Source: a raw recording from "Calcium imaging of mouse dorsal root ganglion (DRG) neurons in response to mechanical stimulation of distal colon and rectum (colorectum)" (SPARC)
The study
The authors image whole mouse dorsal root ganglia (DRGs), T12 to S1, kept ex vivo and still connected to the colorectum, to map which sensory neurons respond to mechanical stimuli (distension, mucosal shear) and chemical stimuli (acidic hypertonic solution, inflammatory soup) in the colorectum.

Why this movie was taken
It is one of many recordings in that survey, not chosen for what it shows. It films the L2 DRG of a 23-week-old male in the zymosan group (treatment not explained in the record). VGLUT2 sensory neurons express GCaMP6f (brighter when calcium rises); widefield. The stimulus, read from the file name, is fluid flow along the colorectal lining; onset times are not recorded. Only a small share of a ganglion's neurons serve the colon. Top: fluorescence as deposited, reduced in size. Bottom: same field, aligned, each spot's rise over its baseline relative to its surroundings (black none, white 4%), lightly smoothed in space and time. It hides field-wide changes; focus shifts, movement or debris can light it up, and rings or crescents during shifts are probably dust on the optics. 175 frames, one in 12 kept, about 0.2 s apart, 0 to about 35 s (timed from this mouse's other recordings); brief events can be missed. Scale not recorded.

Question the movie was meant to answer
Do any neurons in this ganglion change calcium during the recording with mucosal shear, and if so, where and when?

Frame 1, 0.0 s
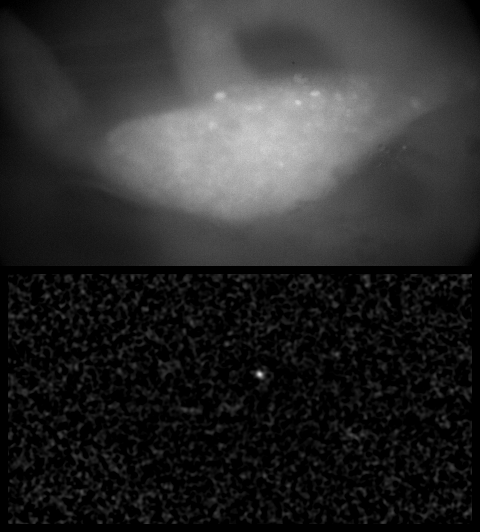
The L2 dorsal root ganglion holds the cell bodies of sensory neurons whose axons split, one branch running to peripheral tissue and the other to the spinal cord. Only a few of these neurons are likely to serve the colorectum. When flow shears the lining, mechanically gated channels in such endings can depolarise them. If spikes reach the soma, voltage-gated calcium channels open and GCaMP6f brightens, typically rising within a fraction of a second and fading more slowly as calcium is cleared. The recording asks which VGLUT2 neurons, if any, do this during shear.

At the start the ganglion is almost entirely quiet. Its packed somata merge into a diffuse glow, because widefield collects light from many depths. Several bright cells near the margin facing the attached nerve-like trunk barely register in the change map, so their brightness is steady: probably strong indicator expression, or high resting calcium in stressed cells.

One soma-sized spot, inside that same margin, is already well above its baseline. It probably marks a neuron with raised calcium, caught during or after firing. Since flow onset is unknown, this could be spontaneous activity or an early shear response; later frames must show whether it decays or repeats.

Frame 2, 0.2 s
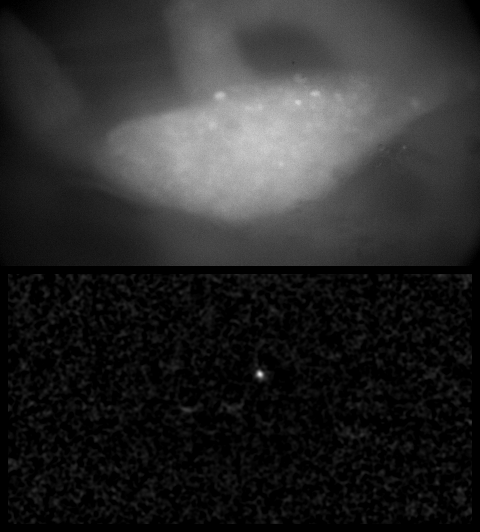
The same single neuron inside the nerve-facing margin still holds raised calcium, and no other soma has clearly joined it. Its signal stays fixed in place, compact and about as strong as before, with no clear decay. That fits GCaMP6f kinetics: in other neurons the indicator takes several tenths of a second or longer to fade after a burst, so 0.2 s is too short to tell continued firing from slow calcium clearance. The smoothing in time also makes some persistence expected.

The faint arcs deeper in the ganglion are barely above the background flicker and are not soma-shaped, so they are more likely slight movement or dust than calcium entry. The steadily bright marginal cells also remain unchanged. With one cell active among many silent neighbours, the activity is cell-specific, but nothing yet links it to shear.

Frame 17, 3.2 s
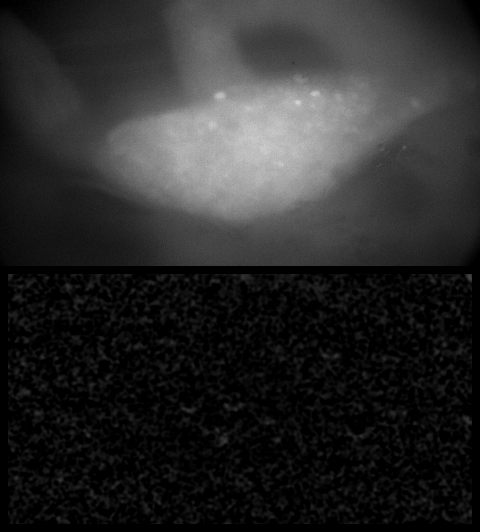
The active neuron inside the nerve-facing margin has cleared its calcium and returned close to rest. Its signal falls smoothly, to about three-quarters by 1 s, to half by about 1.7 s, is only a trace by 2.4 to 2.8 s, and is lost in the flicker by 3.2 s. In the raw fluorescence, the same small soma also sinks back into the surrounding glow. This settles the earlier uncertainty: the neuron was recovering from a burst, with no sign of sustained firing. In sensory neurons generally, such a decay reflects calcium being pumped out across the membrane and into the ER, taken up by mitochondria, and slowly released from GCaMP6f.

A second soma, deeper in the ganglion toward the margin away from the attached nerve-like trunk, may be starting to load as this one recovers: a weak patch appears there at about 2.8 to 3.0 s and is only just above the flicker at 3.2 s. The faint arcs persist while the first cell decays, which further argues against their being calcium transients. Because the first burst began before or at the start of recording, it cannot be tied to shear; spontaneous firing remains equally possible.

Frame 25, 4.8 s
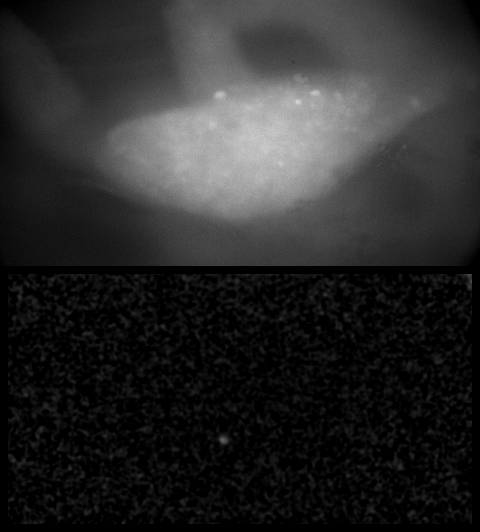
A second neuron, deep in the ganglion toward the margin away from the attached nerve-like trunk, is loading with calcium. The weak patch of 3.2 s stays in place and tightens, by 4.8 s, into a compact soma-sized spot well above the flicker.

The rise has two parts. Most of it comes within about 0.6 s of the start near 2.8 s, reaching just under 1%, and then the signal creeps up to about 1.2% by 4.8 s. A few spikes followed by low, repeated firing would do this, each spike adding calcium before the last is cleared. Light from silent neighbours above and below would also dilute its signal. A focus change is now an unlikely cause: the arcs that report such shifts hold steady until about 4.2 s and fade only at 4.6 to 4.8 s, almost 2 s after the neuron began.

The first neuron stays at rest. This rise starts while the tissue is still undisturbed, so nothing suggests that shear triggered it.

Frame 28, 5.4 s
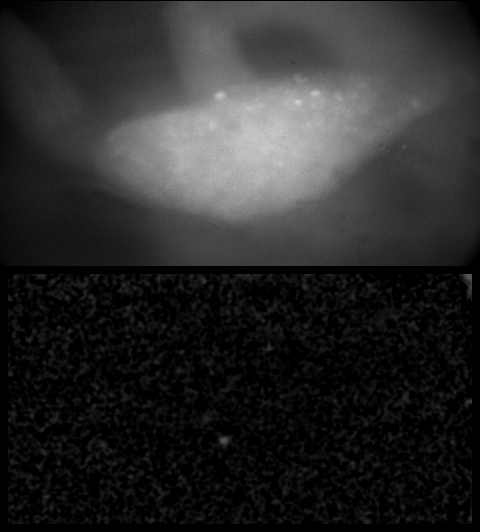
The ganglion has just shifted slightly, probably because flow has begun, while the second neuron simply holds its calcium raised. The tissue moves at about 4.8 s and stays in the new position through 5.4 s, as the dust arcs disappear. In two other shear recordings of this study a similar shift comes at about 4.4 to 4.8 s, and in a distension recording of this same ganglion four shifts of about 5 s each match the expected pressure steps. Movement of the attached bowel therefore probably dates flow onset to about 4.8 s, although the stimulus itself is not recorded.

The second neuron, near the margin away from the attached nerve-like trunk, stays compact, in place and at roughly 1 to 1.5%. A plateau means calcium entry roughly balances removal, so this cell is probably still firing at a low rate. Clearing like the first neuron, it would have lost about a fifth by now, a loss that slower clearance and the smoothing in time could hide. It began about 2 s before the shift and does not step up with it, which favours ongoing firing over a shear response. No other soma clearly rises above the flicker, and the first neuron stays at rest.

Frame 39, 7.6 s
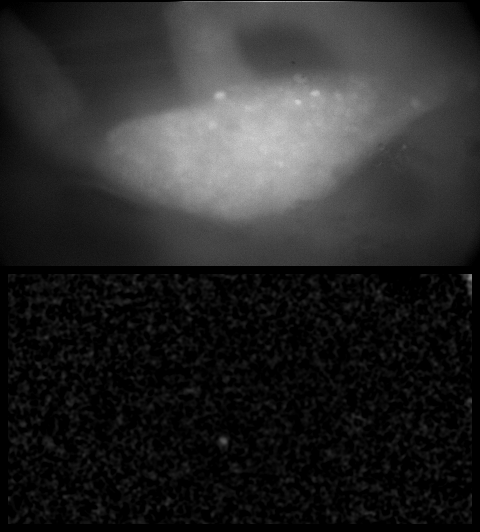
The second neuron keeps its calcium raised while a different neuron, at the nerve-facing margin, fires a brief burst soon after the probable start of flow. Clearing like the first neuron would have left the second with under a quarter of its 4.8 s signal by now. Instead it loses little, so repeated low-rate firing is more likely than one burst, though unusually slow clearance could look similar.

At the nerve-facing margin, a small, fixed spot climbs from a trace at 5.4 s, peaks at about 6.4 s near 2 to 3%, and is gone by 7.6 s. It lies about three soma widths from the first neuron, so it is a separate cell. The steadily bright cells nearby do not change with it, and a soma at the same place also lights up in a distension recording of this ganglion, so movement at the tissue edge is an unlikely cause.

A fainter patch close to the second neuron, under 1%, shows only around 5.6 to 6.2 s. The two rises begin within about a second of the tissue shift, as brief responses to flow onset would. However, the marginal cell also became active before the first pressure step in the distension recording, so spontaneous firing can explain its burst too.

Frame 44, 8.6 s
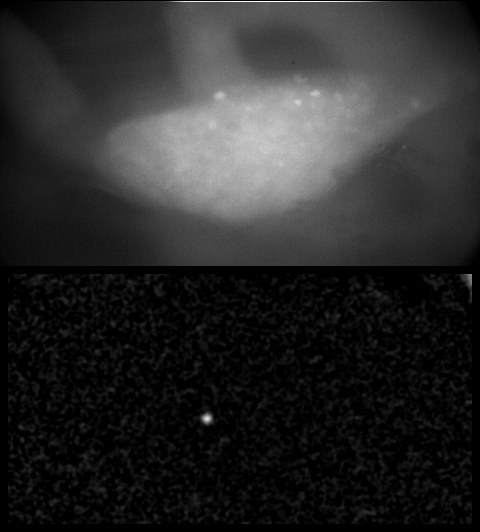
A third neuron, near the middle of the ganglion and a short distance from the second, has fired a strong burst. Its soma goes from a trace at 8.0 s to about 3.5% at 8.6 s, more steeply than the second neuron did. This probably reflects closely spaced spikes opening voltage-gated calcium channels faster than the cell can clear the calcium. It occupies the same place as the faint patch of 5.6 to 6.2 s, so that patch was probably a first, weaker discharge of this cell. The signal stays compact and fixed while neighbouring somata and the bright marginal cells remain steady, so a focus shift is unlikely.

The second neuron meanwhile fades, dropping to roughly a third of its plateau by 8.6 s. Its firing has probably slowed or stopped. The third neuron lies too far away to distort its local reference much, so the loss is real.

The two cells are changing in opposite directions, which argues against a shared drive at this moment. The third neuron is a good candidate for a shear response because flow is probably on, but its burst comes almost 4 s after the tissue shift, and spontaneous firing would look the same.

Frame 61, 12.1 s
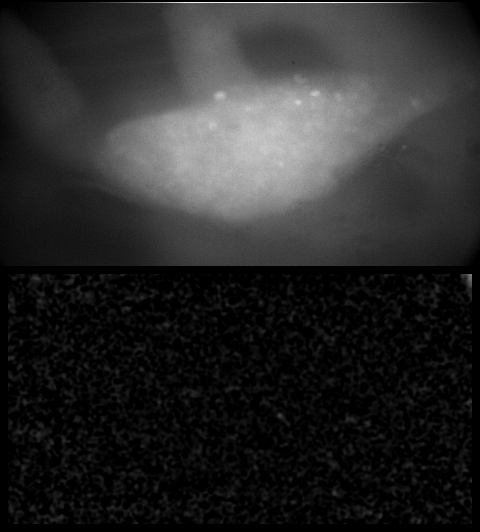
The third neuron has fired a second burst and then cleared its calcium. Its soma stays near peak from 8.6 to 9.3 s, falls to about half by 9.7 s, climbs back to roughly 80% of the peak at 10.1 to 10.3 s, then drops to a trace by 10.9 s and is lost in the flicker by 12.1 s. The rebound appears in the raw fluorescence too, while the steadily bright marginal cells hold within about 1%, so it is renewed calcium entry and not movement. Two bursts about 1.5 s apart, each followed by extrusion and buffering, account for a transient of 3 to 4 s.

The second neuron does not recover its plateau. Its raw fluorescence still sits about 1% above its start, near the detection limit, so slow clearance or a few spikes may linger.

A weak spot in mid-ganglion, some distance from both, appears from about 11.5 s and reaches nearly 1%. A soma at the same place fires clearly in a distension recording of this ganglion, so this is probably a real neuron firing a few spikes. Flow is probably still on, since the tissue keeps its shifted position. Bursts separated by silence could be intermittent shear drive, but spontaneous activity remains possible.

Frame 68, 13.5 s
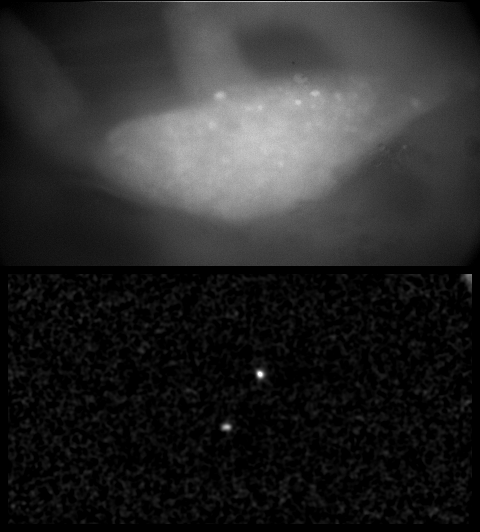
Two neurons far apart in the ganglion have begun loading with calcium within about half a second of each other, the closest thing so far to a shared drive. One lies just inside the nerve-facing margin: a trace at 12.5 s, it is strong by 12.9 s and at the 4% ceiling from 13.1 s, so its true peak is hidden. That speed suggests a burst of closely spaced spikes. It sits exactly where the neuron active at 0 s sat, so the first neuron is firing again. The other, in mid-ganglion, emerges at 12.9 to 13.1 s and is still climbing at 13.5 s, so it is probably still firing.

Both somata also brighten in the raw fluorescence, while the bright marginal cells stay steady, which argues against a focus shift. The weak mid-ganglion spot that began near 11.5 s holds to about 13 s and then fades, so three cells overlap briefly.

Many silent cells separate the pair, so spread between neighbours is unlikely. Shear reaching two colorectal endings could explain the timing, as could chance. The tissue shifted about 8 s earlier and does not shift again now, so this is not a response to flow onset. The first neuron was also active at 0 s, before the probable start of flow, so it does not need shear to fire.

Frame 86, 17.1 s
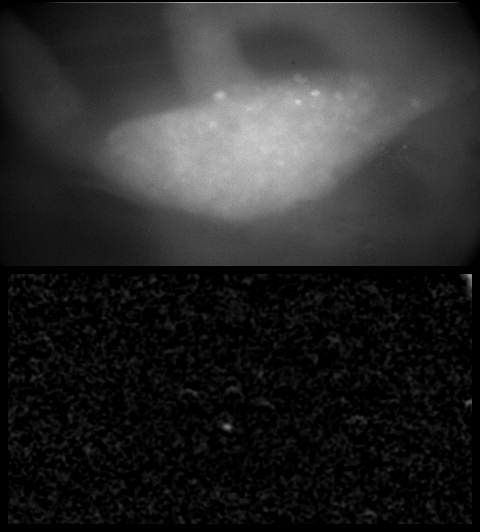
Both neurons have stopped firing strongly and are clearing their calcium, but on different schedules. The first neuron, inside the nerve-facing margin, stays high to 14.1 s, falls to about half by 14.9 s and near 1% by 15.9 s, and is only just above the flicker by 17.1 s; its soma also sinks back into the raw glow. The time course resembles its recovery after 0 s, as expected of one cell clearing two similar bursts.

The mid-ganglion neuron climbs until about 14.3 s, when it too reaches the ceiling, then declines in steps. Its signal turns up again near 15.5 s and once more near 16.8 s, and still holds about 1.5% at 17.1 s. The raw fluorescence shows the same upturns while the bright marginal cells stay steady, so this cell probably fired two or more weaker bursts about 1.3 s apart as it recovered. That explains its longer transient better than slow extrusion does.

The near-shared start therefore did not become sustained, matched activity, and no other soma clearly joined. Brief shear-evoked bursts that adapt remain possible, as does coincidental spontaneous firing. The faint arcs return near 17.1 s without soma-like shape, so I still read them as focus or dust effects.

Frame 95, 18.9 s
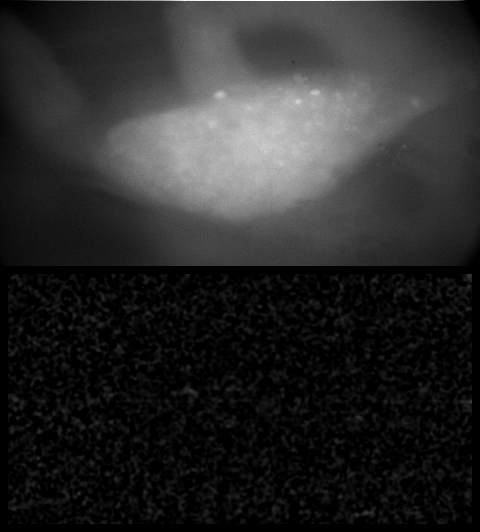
The mid-ganglion neuron has finished clearing its calcium, and the ganglion is back near rest. Its soma fades by 17.3 s, is only a trace by 17.7 s and is lost in the flicker from about 18.1 s, ending a transient of roughly 5 s. This last fall is quicker than its stepped decline after 14.7 s, as expected if late bursts, the last near 16.8 s, had held calcium up until firing stopped, and not slow extrusion in this cell. Movement or noise near the detection limit could still sharpen the drop.

No other soma clearly activates, and the cell inside the nerve-facing margin stays silent. A faint arc persists and looks a little more compact by 18.9 s, but remains too weak to call. The tissue still holds its shifted position, so flow is probably still on; if so, it is driving no detectable sustained firing here.

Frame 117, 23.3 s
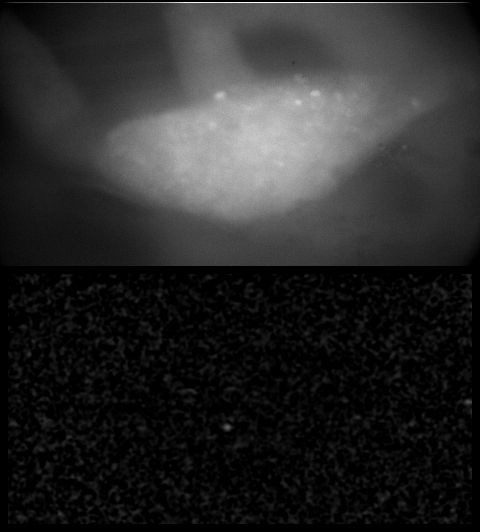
The third neuron and the mid-ganglion neuron of 13 s fire again, one after the other, ending the quiet spell. The third neuron, exactly where it fired at 8.6 s, is a trace at 20.3 s, reaches roughly 2 to 3% at 20.7 to 20.9 s and is lost in the flicker by 21.9 s, a single short burst. The match in place with its earlier, stronger burst makes movement or passing debris an unlikely cause. It fades faster than the other cells did, probably because it fired only briefly.

The mid-ganglion neuron, also in the same place as before, is a trace at 21.9 s and holds a compact, fixed signal of about 1.2 to 1.7% from 22.5 to 23.3 s, more like continued low-rate firing than its strong burst at 13 s.

Both cells have now fired in separate episodes while the tissue is in its shifted position, with flow probably on throughout. The third neuron's two episodes start about 12 s apart and the mid-ganglion cell's about 9 s apart, so they do not share a rhythm. Their order could reflect endings with different thresholds, weak coupling between neighbours, or chance. The faint arc of 18.9 s has not become soma-like, so it still looks like an optical or focus effect.

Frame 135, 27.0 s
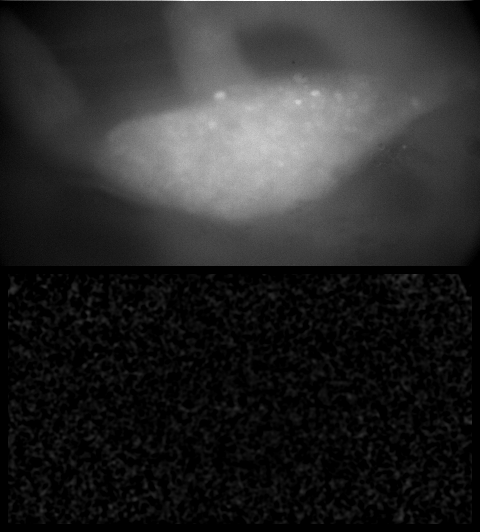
The mid-ganglion neuron has stopped firing and cleared its calcium, and the ganglion is silent as flow probably ends. Its soma peaks at 22.9 s, dips, recovers to nearly the same level at 23.7 to 23.9 s, is only a trace by 24.5 s, and is lost in the flicker by 25.1 s, a small transient of about 3 s. The second peak fits low-rate firing that continued to about 23.9 s and then ended. A small tissue or focus shift may sharpen the drop, but this soma's stronger burst near 14 s shows the cell itself is real.

From 25.1 to 27.0 s no soma clearly activates, including the earlier responders. At about 26.7 to 27.0 s the tissue starts moving back toward its original position. In two other shear recordings of this study the tissue also starts back at about 26.5 to 26.7 s, so this probably marks the end of flow, about 22 s after it began. The last clear firing stopped almost 2 s before that, and no neuron answers the change itself, so these cells show no off-response.

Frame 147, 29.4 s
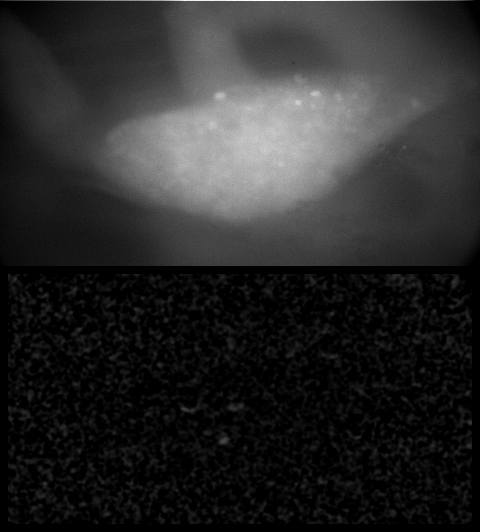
The second neuron, near the margin away from the attached nerve-like trunk, is loading with calcium again, about 2 s after flow probably stopped. It lies exactly where it did from 4.8 to 8.2 s. Its signal lifts faintly from about 28.4 s, clears the flicker at about 29.1 s and stands at roughly 1 to 1.2% by 29.4 s. A start this gradual suggests a few spikes adding up more than one sharp burst, much like its earlier activity.

Two mid-ganglion arcs strengthen together from 27.4 to 29.0 s, with the same shape, orientation and place as the pair seen before 4.8 s. Two somata would hardly produce that. The tissue has returned close to its starting position and the same dust has come back into register, so the arcs report movement, not calcium. The neuron's spot is rounder, appears later and repeats a known soma, which favours calcium.

This neuron began both of its clear rises outside the probable flow period, one before it and one after it. Shear did not trigger those rises; spontaneous firing, or drive from another part of its field, fits better.

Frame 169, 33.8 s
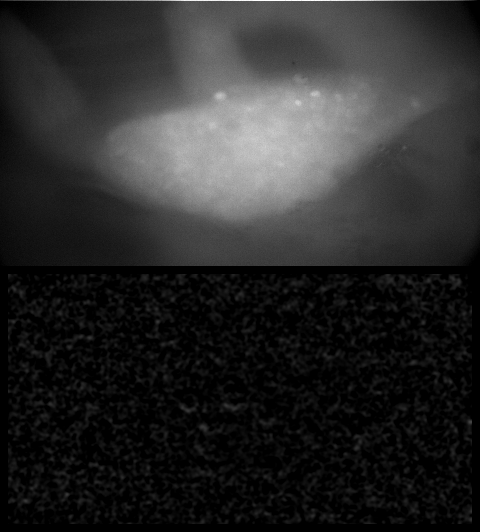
The second neuron has stopped firing and cleared its calcium, ending a small transient of about 2 to 3 s. Its soma holds roughly 0.8 to 1.2% through 31.2 s, is only a trace at 31.6 s and is lost in the flicker by 32.4 s. Holding for over a second after the onset suggests a few spikes spread over that time and not one brief burst, although slow clearance and the smoothing in time could also contribute.

The paired arcs persist after this soma fades, so the two signals have different causes; that favours calcium for the round spot and a tissue shift for the arcs. A faint spot in mid-ganglion at 33.8 s, apart from the earlier responders, is too weak to call.

With the tissue back near its original position and flow probably off, activity has not ceased: it has passed to a cell that was also active before flow. The first neuron, the third neuron and the mid-ganglion cell of 13 s are silent. That pattern separates ongoing firing in the second neuron from firing seen during probable flow in the third and mid-ganglion cells, although under 8 s of quiet after flow is too short to show that shear drove those two.

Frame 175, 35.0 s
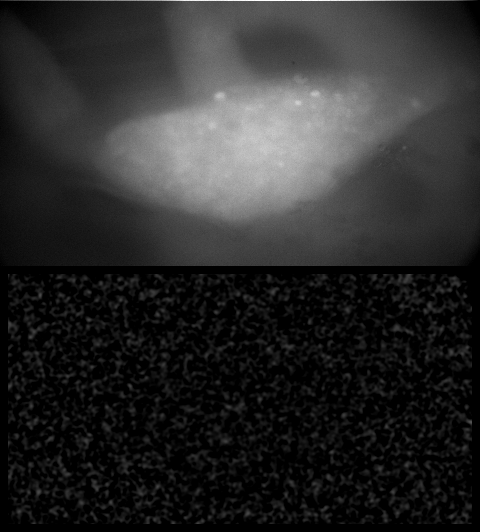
The second neuron fires once more as the recording ends, while every other soma is at rest. Its signal starts near 34.2 s and reaches roughly 1% at 34.6 to 34.8 s, exactly where it fired at 4.8 and 29.4 s. It is probably still raised at 35.0 s, so its course cannot be followed. The separate faint spot from 33.8 s fades within about half a second and remains too weak to call.

The flicker strengthens across the whole field in the last frame because the smoothing in time has no later frames to draw on, as it did at 0 s. The paired arcs are partly hidden by it and show no clear sign of having moved.

Across the 35 s, a handful of neurons fired in short, mostly staggered bursts, the strongest near 8.6 and 13 to 15 s, while the rest showed no detectable response. The third, marginal and mid-ganglion cells were strongest while flow was probably on, from about 4.8 to 26.7 s, but the first neuron was also active before it and the second both before and after. Such sparse activity could include colorectal afferents responding to shear on top of spontaneous firing; repeated trials would be needed to separate them.

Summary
VGLUT2 sensory neurons carry signals from peripheral endings toward the spinal cord. When spikes reach the soma, voltage-gated channels admit calcium and GCaMP6f brightens, then fades as calcium is cleared. Most neurons here showed no detectable change; five clearly did, and a sixth probably did. A neuron inside the nerve-facing margin was active at 0 s and again from 12.5 s. A second, deeper neuron held a small rise from about 2.8 to 8.2 s and rose again at 29 to 31.4 s and at 34.6 s. A third, near mid-ganglion, rose faintly near 5.8 s, fired two bursts between 8 and 10.3 s, and fired again near 20.8 s. A separate cell at the nerve-facing margin fired once, at 6.4 s. A mid-ganglion cell fired strongly from 13 s, with weaker bursts at 15.5 and 16.8 s, and again from 21.9 to 24.5 s. A weak mid-ganglion rise came at 11.5 to 13 s. The ganglion itself shifted at about 4.8 s and began to return at about 26.7 s, probably marking flow on and off.

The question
Partly. Yes, some neurons change calcium, at the places and times above. Flow timing is not recorded, but the tissue shift probably dates it: two other shear recordings shift and return at nearly the same times, and a distension recording of this same ganglion shifts in four steps of about 5 s. On that timing, the third, mid-ganglion and 6.4 s marginal neurons fired only during flow, so they are the best candidates for a shear response. The first neuron was also active before flow, and the second began before it and fired again after it, so those two do not need shear. The movie does not show that shear caused any rise. Episodes began about as often without flow (about four in 13 s) as with it (about eight in 22 s), only about 13 s without flow were filmed, and the third and 6.4 s neurons were also active before the first pressure step in the distension recording.

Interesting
1. Four neurons fired in separate episodes, at intervals from about 9 to 26 s that share no rhythm. I am confident of the repeats, not of the cause. Mucosal afferents are usually silent at rest and answer light stroking with a brief burst [PMC6288476], so ongoing firing points to other afferents, to sensitisation after zymosan, or to nerves from elsewhere. In an inflamed paw, blocking the nerve silenced such activity in the ganglion [PMC11017743]. Blocking the colorectal nerve, with logged flow times, repeated trials and saline mice, would test it here.

2. Several active cells lie close together: the second and mid-ganglion somata are near neighbours, and the third is a few soma widths away. In mouse colitis, gap-junction coupling among satellite glia increases and contributes to neuronal hyperexcitability [PMC4602093]. Low confidence here; the neighbours fired mostly at different times, and shared targets or chance would fit too. Gap-junction blockers and retrograde tracing from the colon could separate these.

3. Calcium took different time courses: a smooth rise and fall in the first neuron, repeated bursts about 1.3 to 1.5 s apart in the third and mid-ganglion cells, and a low plateau in the second. This probably reflects different firing patterns; moderate confidence, since depth and focus affect amplitude. Simultaneous electrical recording would decide.

